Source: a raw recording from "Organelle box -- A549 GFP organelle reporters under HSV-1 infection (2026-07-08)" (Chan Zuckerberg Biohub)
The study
Live A549 human lung adenocarcinoma cells, each well with one GFP-tagged organelle marker, are filmed uninfected or with mCherry-tagged herpes simplex virus 1 (HSV-1) at MOI 3.

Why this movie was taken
It is one of 32 infected fields (wells B1, C1) for this marker, alongside 18 uninfected control fields (wells A1, D1), collected to follow organelles, cell form and nuclei over time. It was not chosen for what it shows and may be uneventful. Four panels show one field. Top left: GFP-SEC61B, an endoplasmic reticulum marker, maximum projection that may not span the whole cell depth. Top right: label-free phase, computed from brightfield, one plane. Bottom left: virus mCherry, which fills infected cells, one plane. Bottom right: Hoechst (DNA), one plane. Spinning-disk confocal; 7 frames at 0, 3, 6, 9, 12, 15 and 18 h after virus addition; 0.351 µm per pixel. Cells can move, divide or detach unseen between frames. Fluorescence is reduced in size, with gamma 0.7 and fixed contrast; the brightest parts can saturate. Bleaching, drift and focus are uncorrected, so single-plane changes may reflect focus.

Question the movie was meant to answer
Do the ER marker, cell shape, viral mCherry and DNA stain change over 18 h after virus addition, and if so when and in which cells?

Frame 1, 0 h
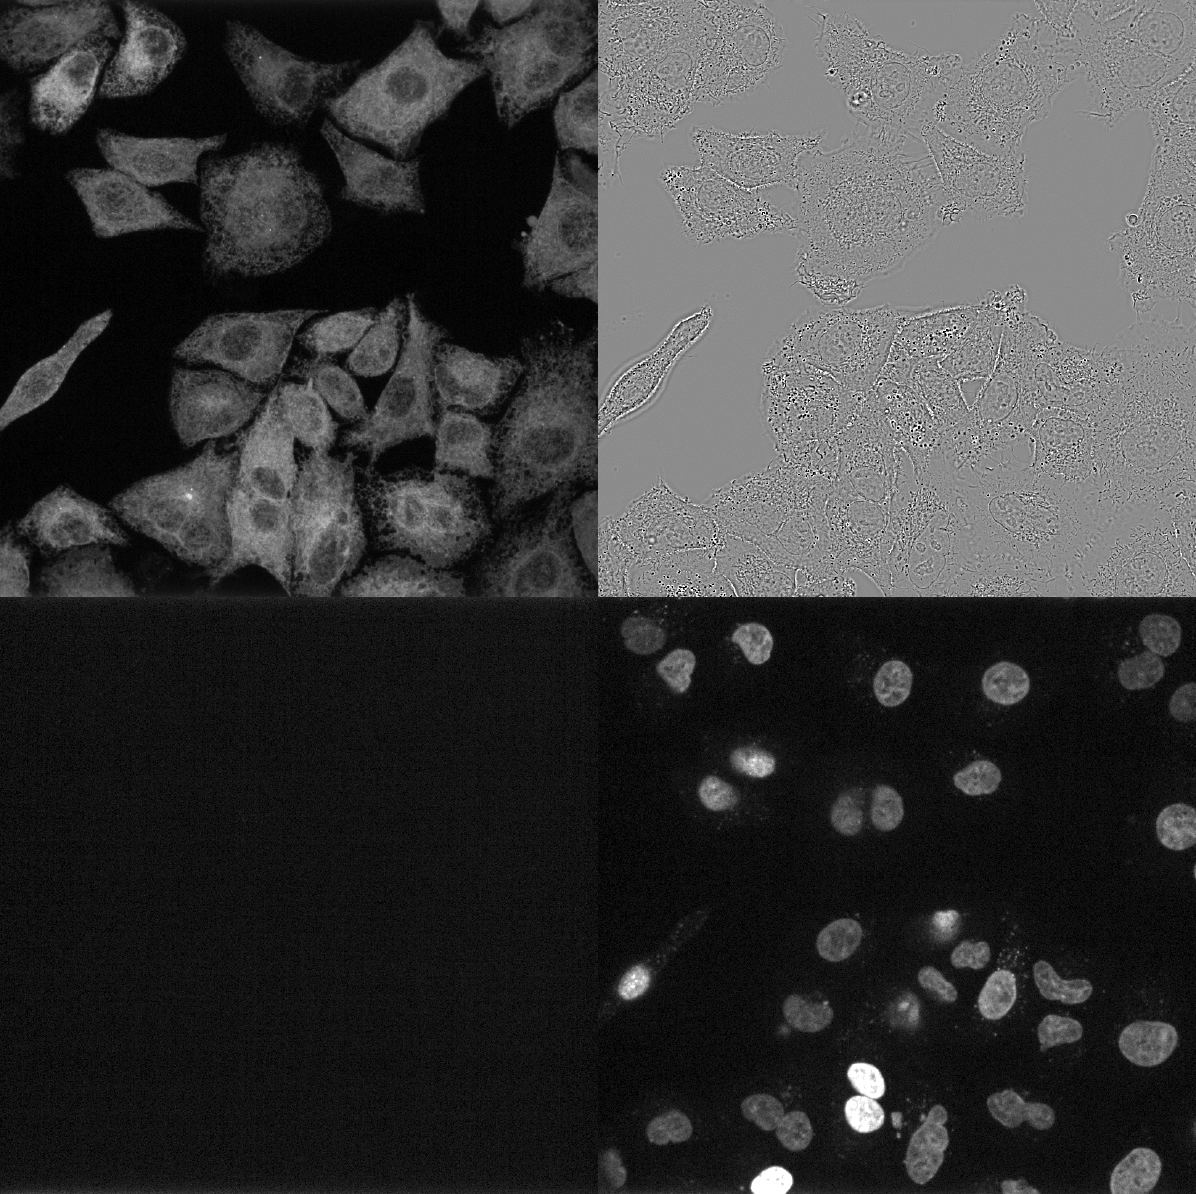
These A549 cells are lung carcinoma cells with alveolar type II-like features, growing as loose epithelial islands with open gaps between them. Their ER is marked by GFP-SEC61B, a subunit of the Sec61 channel through which new secretory and membrane proteins enter the ER. The ER is continuous with the nuclear envelope, so it matters to HSV-1 in two ways: viral glycoproteins are made there, and new capsids bud through the nuclear membranes. In other work, incoming capsids travel along microtubules to nuclear pores and release their DNA. Viral genes are then expressed in a cascade, and replication compartments enlarge in the nucleus, pushing host chromatin to its edge. The mCherry should report which cells reach viral gene expression.

At 0 h the cells are at baseline. No cell has mCherry above background, as expected before viral proteins accumulate, although this cannot exclude bound or entering particles. The ER spreads from around the nucleus into a lacy periphery, leaving nuclei as darker ovals, and most cells are flat and well attached; one isolated cell is spindle-shaped. Nuclei are mostly smooth-edged with textured chromatin. The cells already differ: reporter level varies, some appear binucleate, including the large spread cell, and a few nuclei stain far more strongly, perhaps through DNA content or dye uptake. Later changes must be judged against this variation.

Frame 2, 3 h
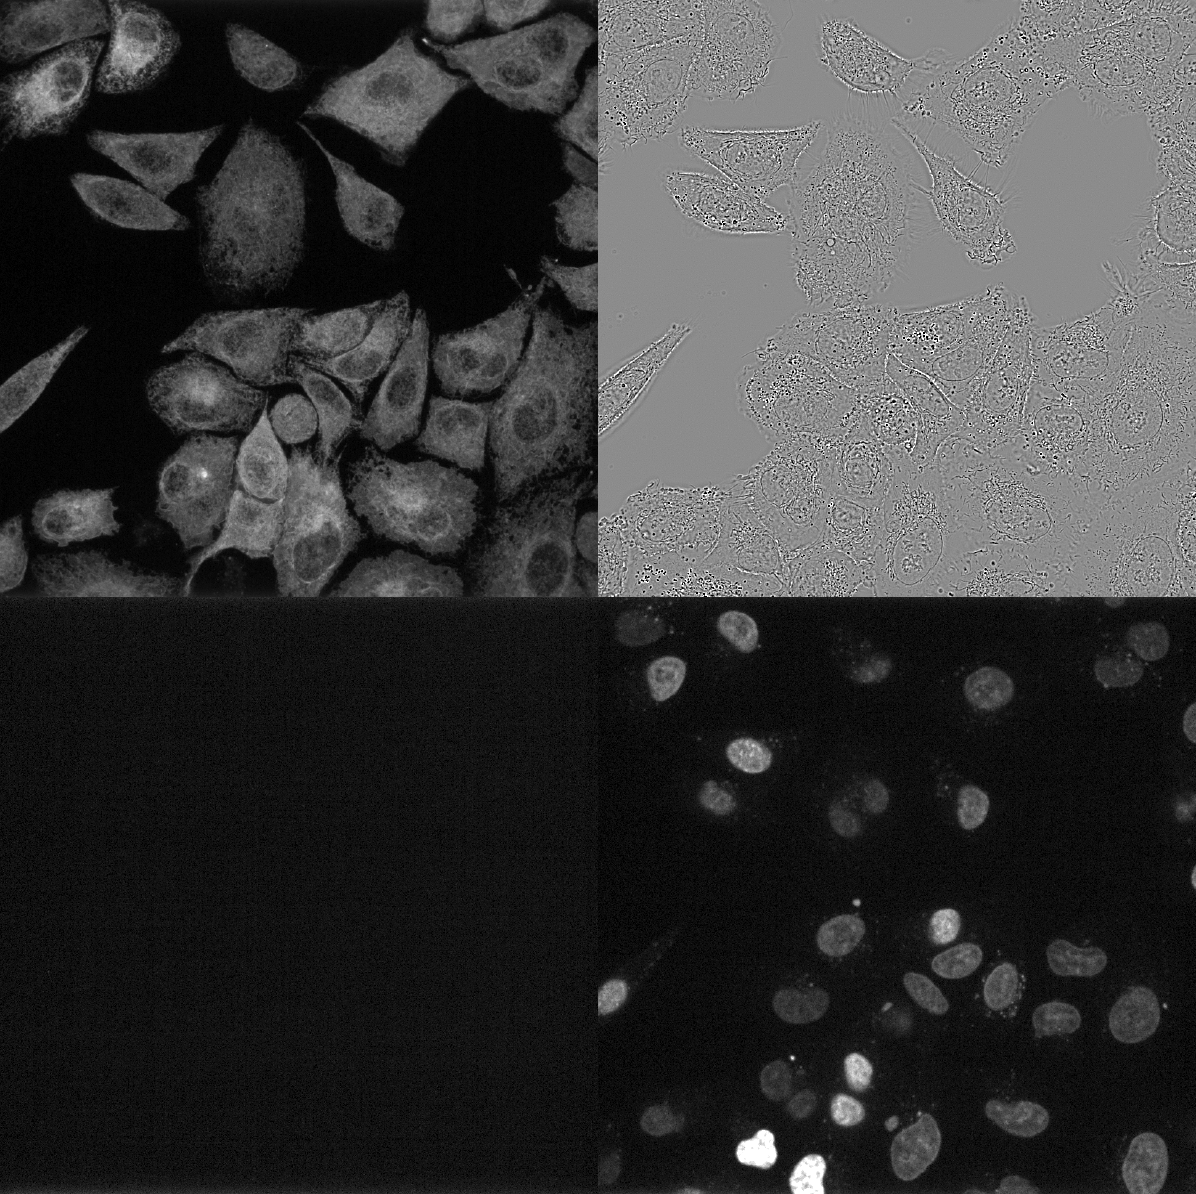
The cells are remodelling their shape and adhesion before any viral reporter is detectable. mCherry remains at background in every cell, so viral expression could be under way but too low to see, or the tagged protein may come later in the cascade.

Several cells at the island edges have pulled in their margins. One now trails a long tail, another has become compact, and the large spread cell has narrowed, with fine fibres radiating from its edge, probably adhesions left as the membrane retracts. In the lower island one cell has become round, and its dim DNA gives no clear sign of mitosis. The field's cell-covered area stays flat overall, whereas uninfected fields spread by about 14–35% over the same three hours. Failure to spread is therefore probably the first difference linked to infection, although single-cell migration and effects of the inoculum cannot be excluded.

GFP-SEC61B still forms a perinuclear-to-peripheral network, with no ER collapse. Nuclei show no consistent chromatin margination; dimmer ones may be out of focus. The strongly stained nuclear pair now lies in two cells with a boundary between them, so that apparent binucleate cell was probably two neighbours.

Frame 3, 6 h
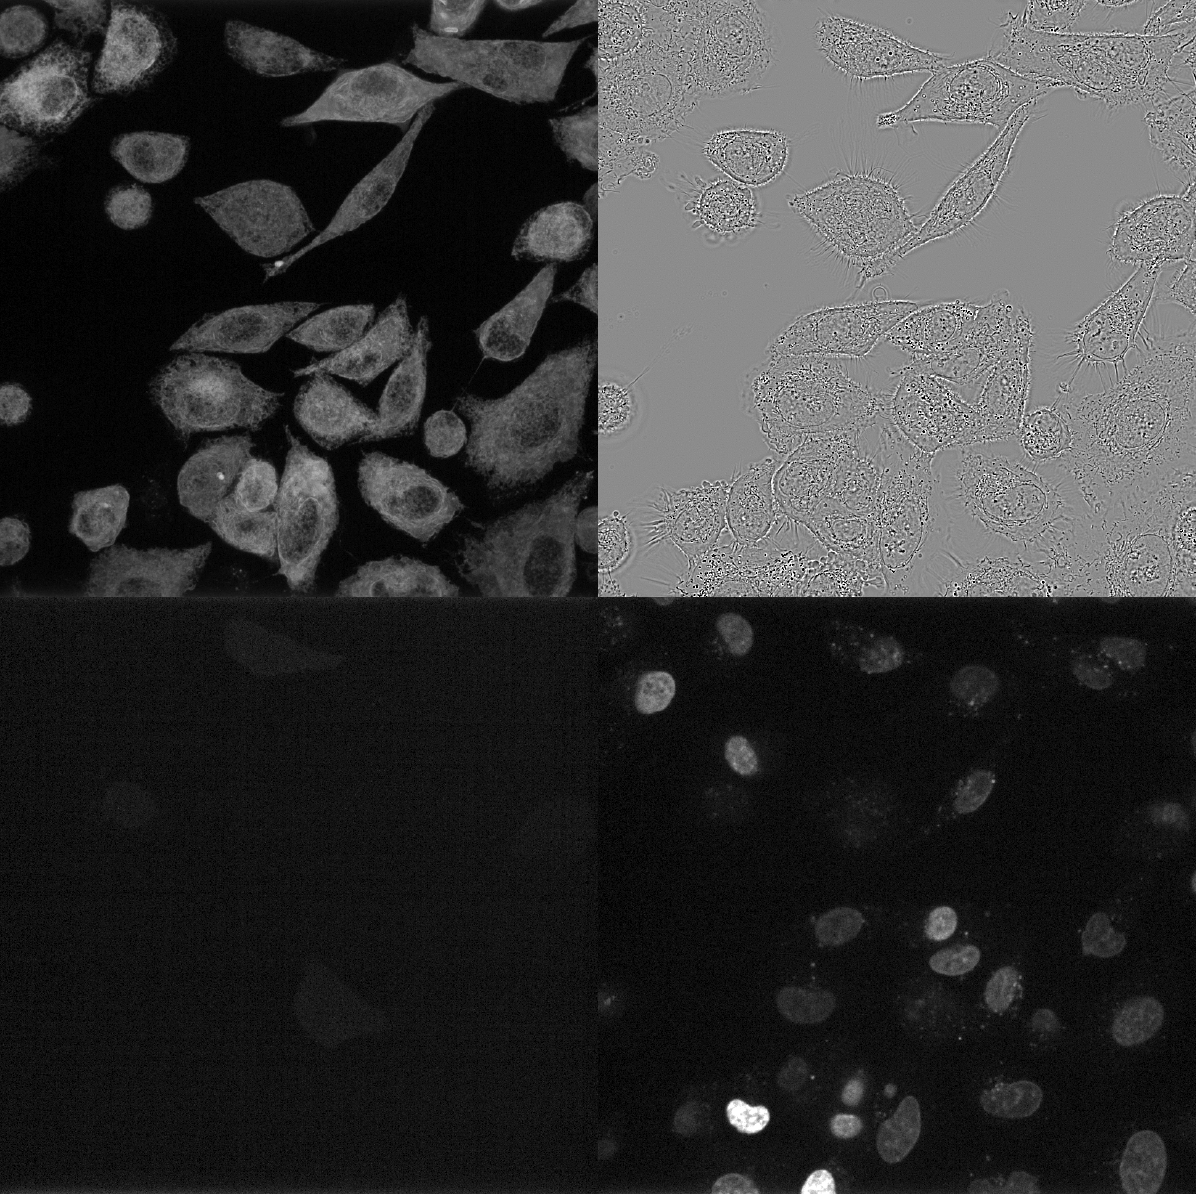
The first cells have crossed the threshold of detectable viral expression. Faint mCherry now fills four: one elongated cell in the upper group, one rounded cell, a compact cell in the lower island and, weakest, a cell at the right edge. HSV-1 entry is not perfectly synchronous, so differences in incoming genomes or in the pace of the viral cascade probably explain why these cells lead.

Contraction is much more widespread than mCherry. The large spread cell has shrunk further, the spindle cell has rounded up at the end of a thin fibre, and gaps have opened in the lower island. Retraction fibres show adhesions outlasting the withdrawing membrane. Cell-covered area has fallen by about a fifth since 0 h, while uninfected fields spread over the same hours. This links the contraction to the infected wells, so infection still below detection is probably loosening adhesion and the cytoskeleton, although the inoculum itself could contribute.

The ER remains a network; its denser look in compact cells probably reflects thickness. Nuclei of several contracted cells, including two mCherry-positive ones, are dim, probably lifted out of focus, so chromatin changes cannot be judged there.

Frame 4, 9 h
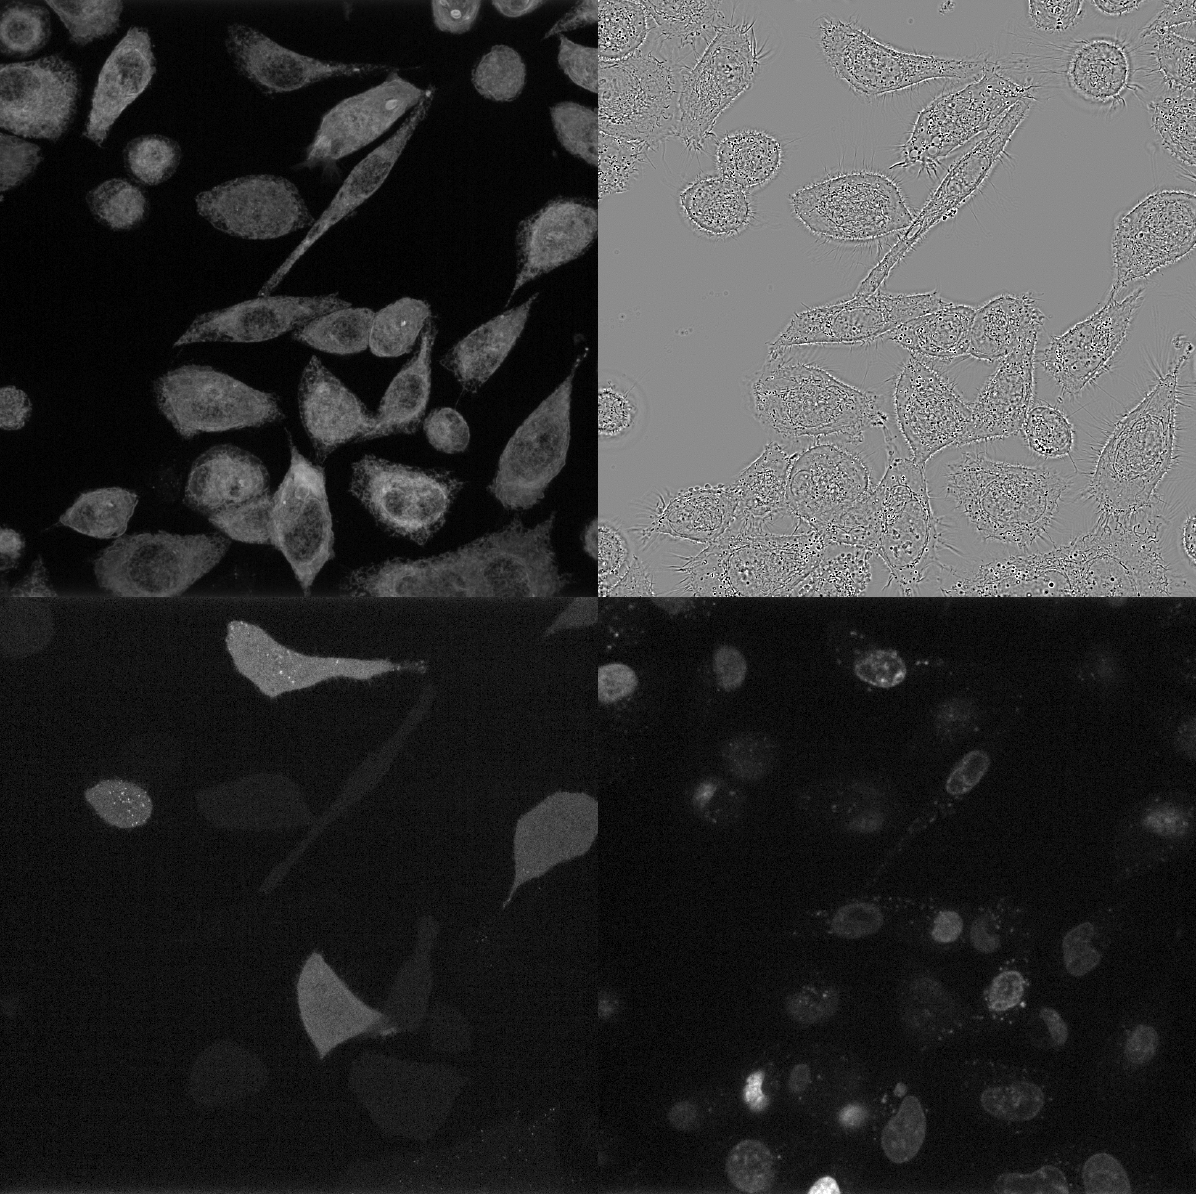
Viral gene expression has accelerated in the leading cells and become detectable in a second group. The elongated upper cell, one of the paired round cells, the compact lower-island cell and the right-edge cell have risen from near threshold to strong mCherry. Faint signal now fills the narrow tapered cell, its shrunken neighbour, several lower-island cells and a large flat cell below them; the second round cell is only just above background. This stagger fits unequal starts or paces of infection.

Infection is now probably reshaping nuclei: DNA in the tapered cell and a faintly positive lower-island cell forms a rim around a darker interior, and the elongated leader has peripheral clumps. Expanding replication compartments would do this, although a similar, weaker rim in an apparently mCherry-negative cell calls for caution, since some uninfected nuclei also look faintly rimmed. Puncta in two leaders could be viral assemblies or vesicles.

Contraction continues even without visible mCherry; one upper cell has rounded and a broad right-hand cell has narrowed. The ER persists as a network, with denser perinuclear signal in one faintly positive cell but no shared change across infected cells.

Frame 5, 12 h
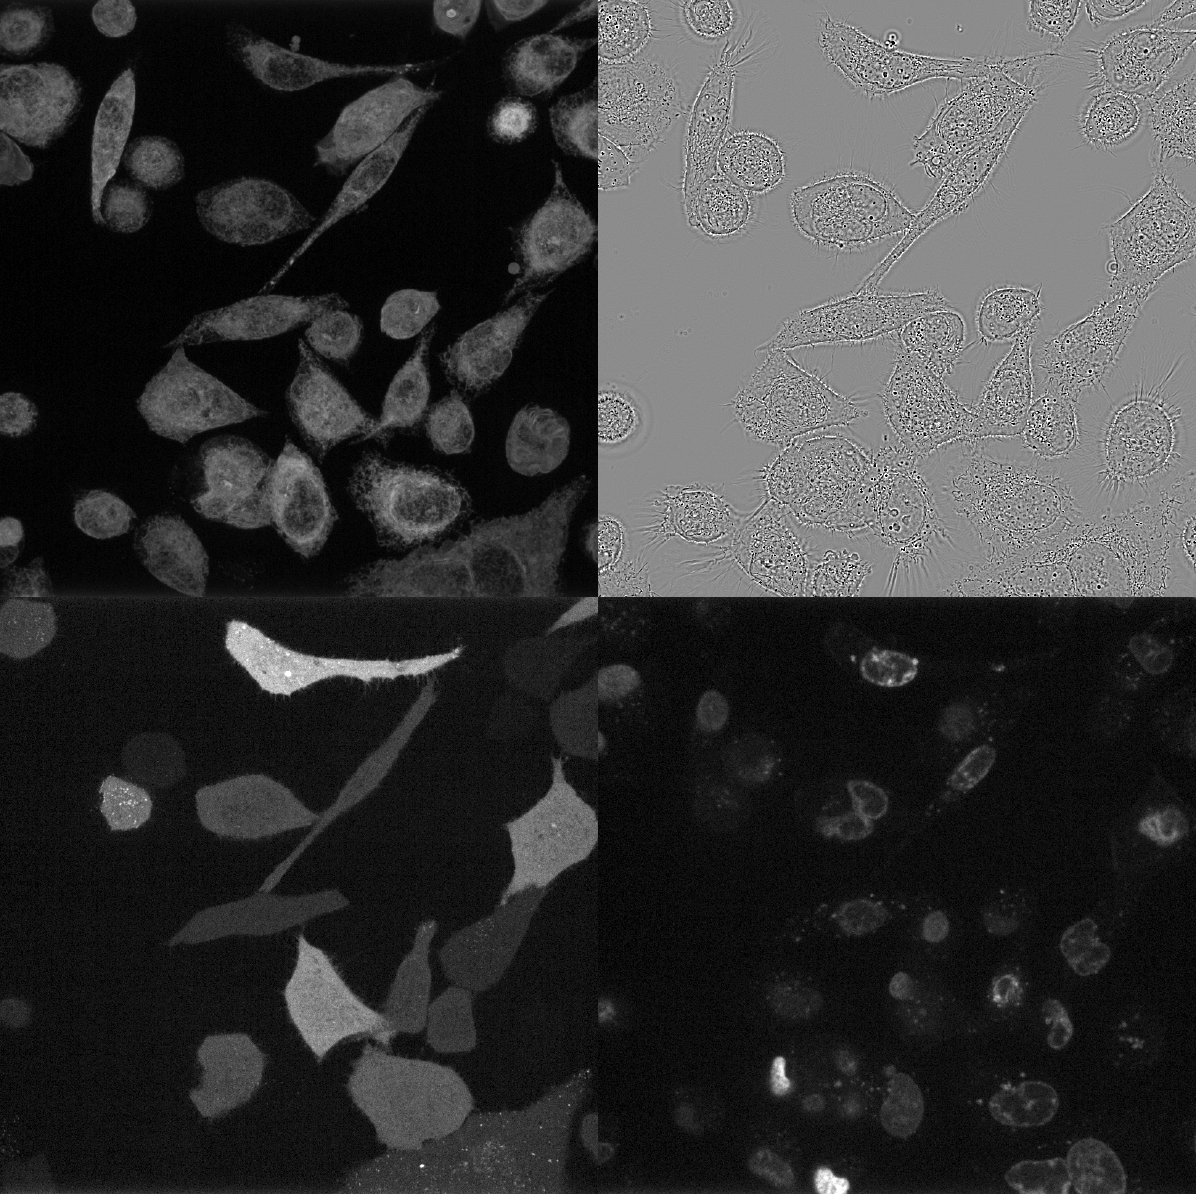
Infection is spreading through the cascade across much of the field; about three-fifths of the cell-covered area now carries mCherry. The leaders have brightened again, the faint second group now has clear signal, and a third group has crossed detection: the long cell above the lower island, the cell below the right-edge leader and several upper-right cells. New entrants this late could be slow primary infections; secondary spread is possible but untested here.

Chromatin is being pushed outward more widely. The shrunken large cell has two touching nuclei with DNA rims, and a strengthening lower-island cell shows a rim with clumps, consistent with expanding replication compartments. The long cell has become mCherry-positive without its weak rim strengthening, so that rim was not a reliable early sign of infection.

The tapered right-hand cell has rounded on retraction fibres without clear mCherry, and it has probably entered mitosis: its nuclear outline is gone, its DNA is broken into scattered compact clumps and its ER lies in curved sheets. Elsewhere perinuclear ER is dense in positive and negative cells alike, with lacy periphery persisting, so no infection-specific ER change is evident.

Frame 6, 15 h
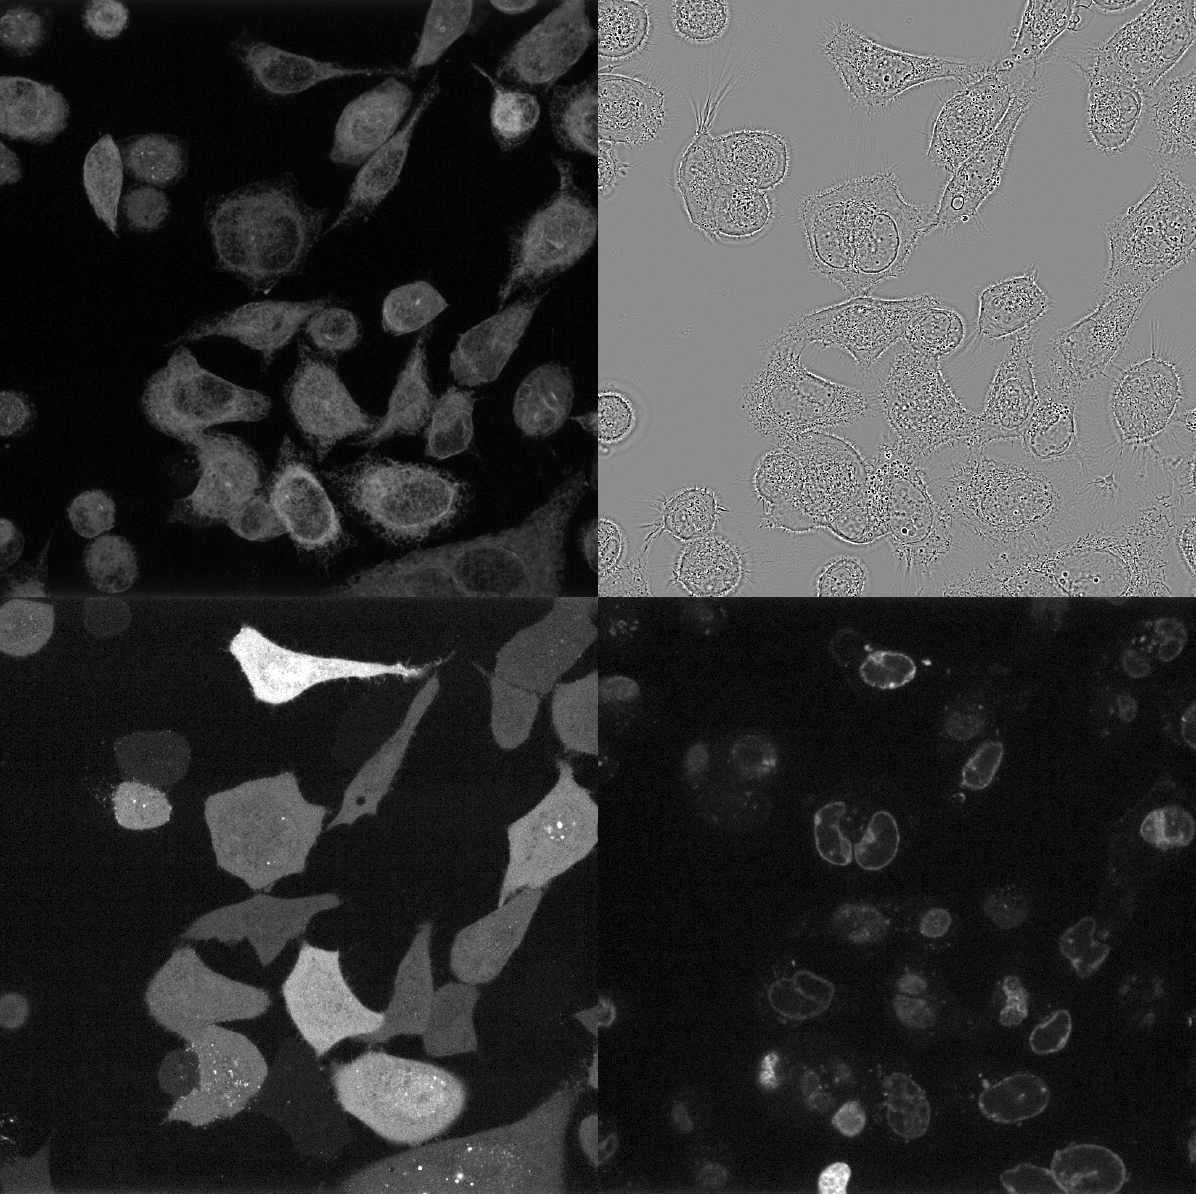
The infection is deepening where it is established and still reaching new cells. The elongated leader is near saturation. One lower-island cell has leapt from undetectable almost to the level of the infected neighbour it now touches, a larger first step than any other tracked cell made. Its mCherry joins the neighbour's with almost no gap, so viral protein may be passing through an early fusion, although a phase boundary remains and fast expression is possible. Another island cell and the oval upper cell are just faintly positive.

In several infected nuclei chromatin now forms thin, smooth rims, while the leader keeps a thick, patchy one. This fits replication compartments filling the interior. The large binucleate cell has respread with both nuclei rimmed, so contraction is reversible even during infection.

The rounded right-hand cell still has dispersed DNA clumps and sheet-like ER, so it is probably stalled in mitosis. Its mCherry is barely above background. HSV-1 ICP0 is known to disrupt centromeres and stall cells in early mitosis (PMC3447814). mCherry puncta have multiplied over or beside the nucleus in two strong cells. Elsewhere the ER stays lacy, with a few bright foci over one round cell's nucleus.

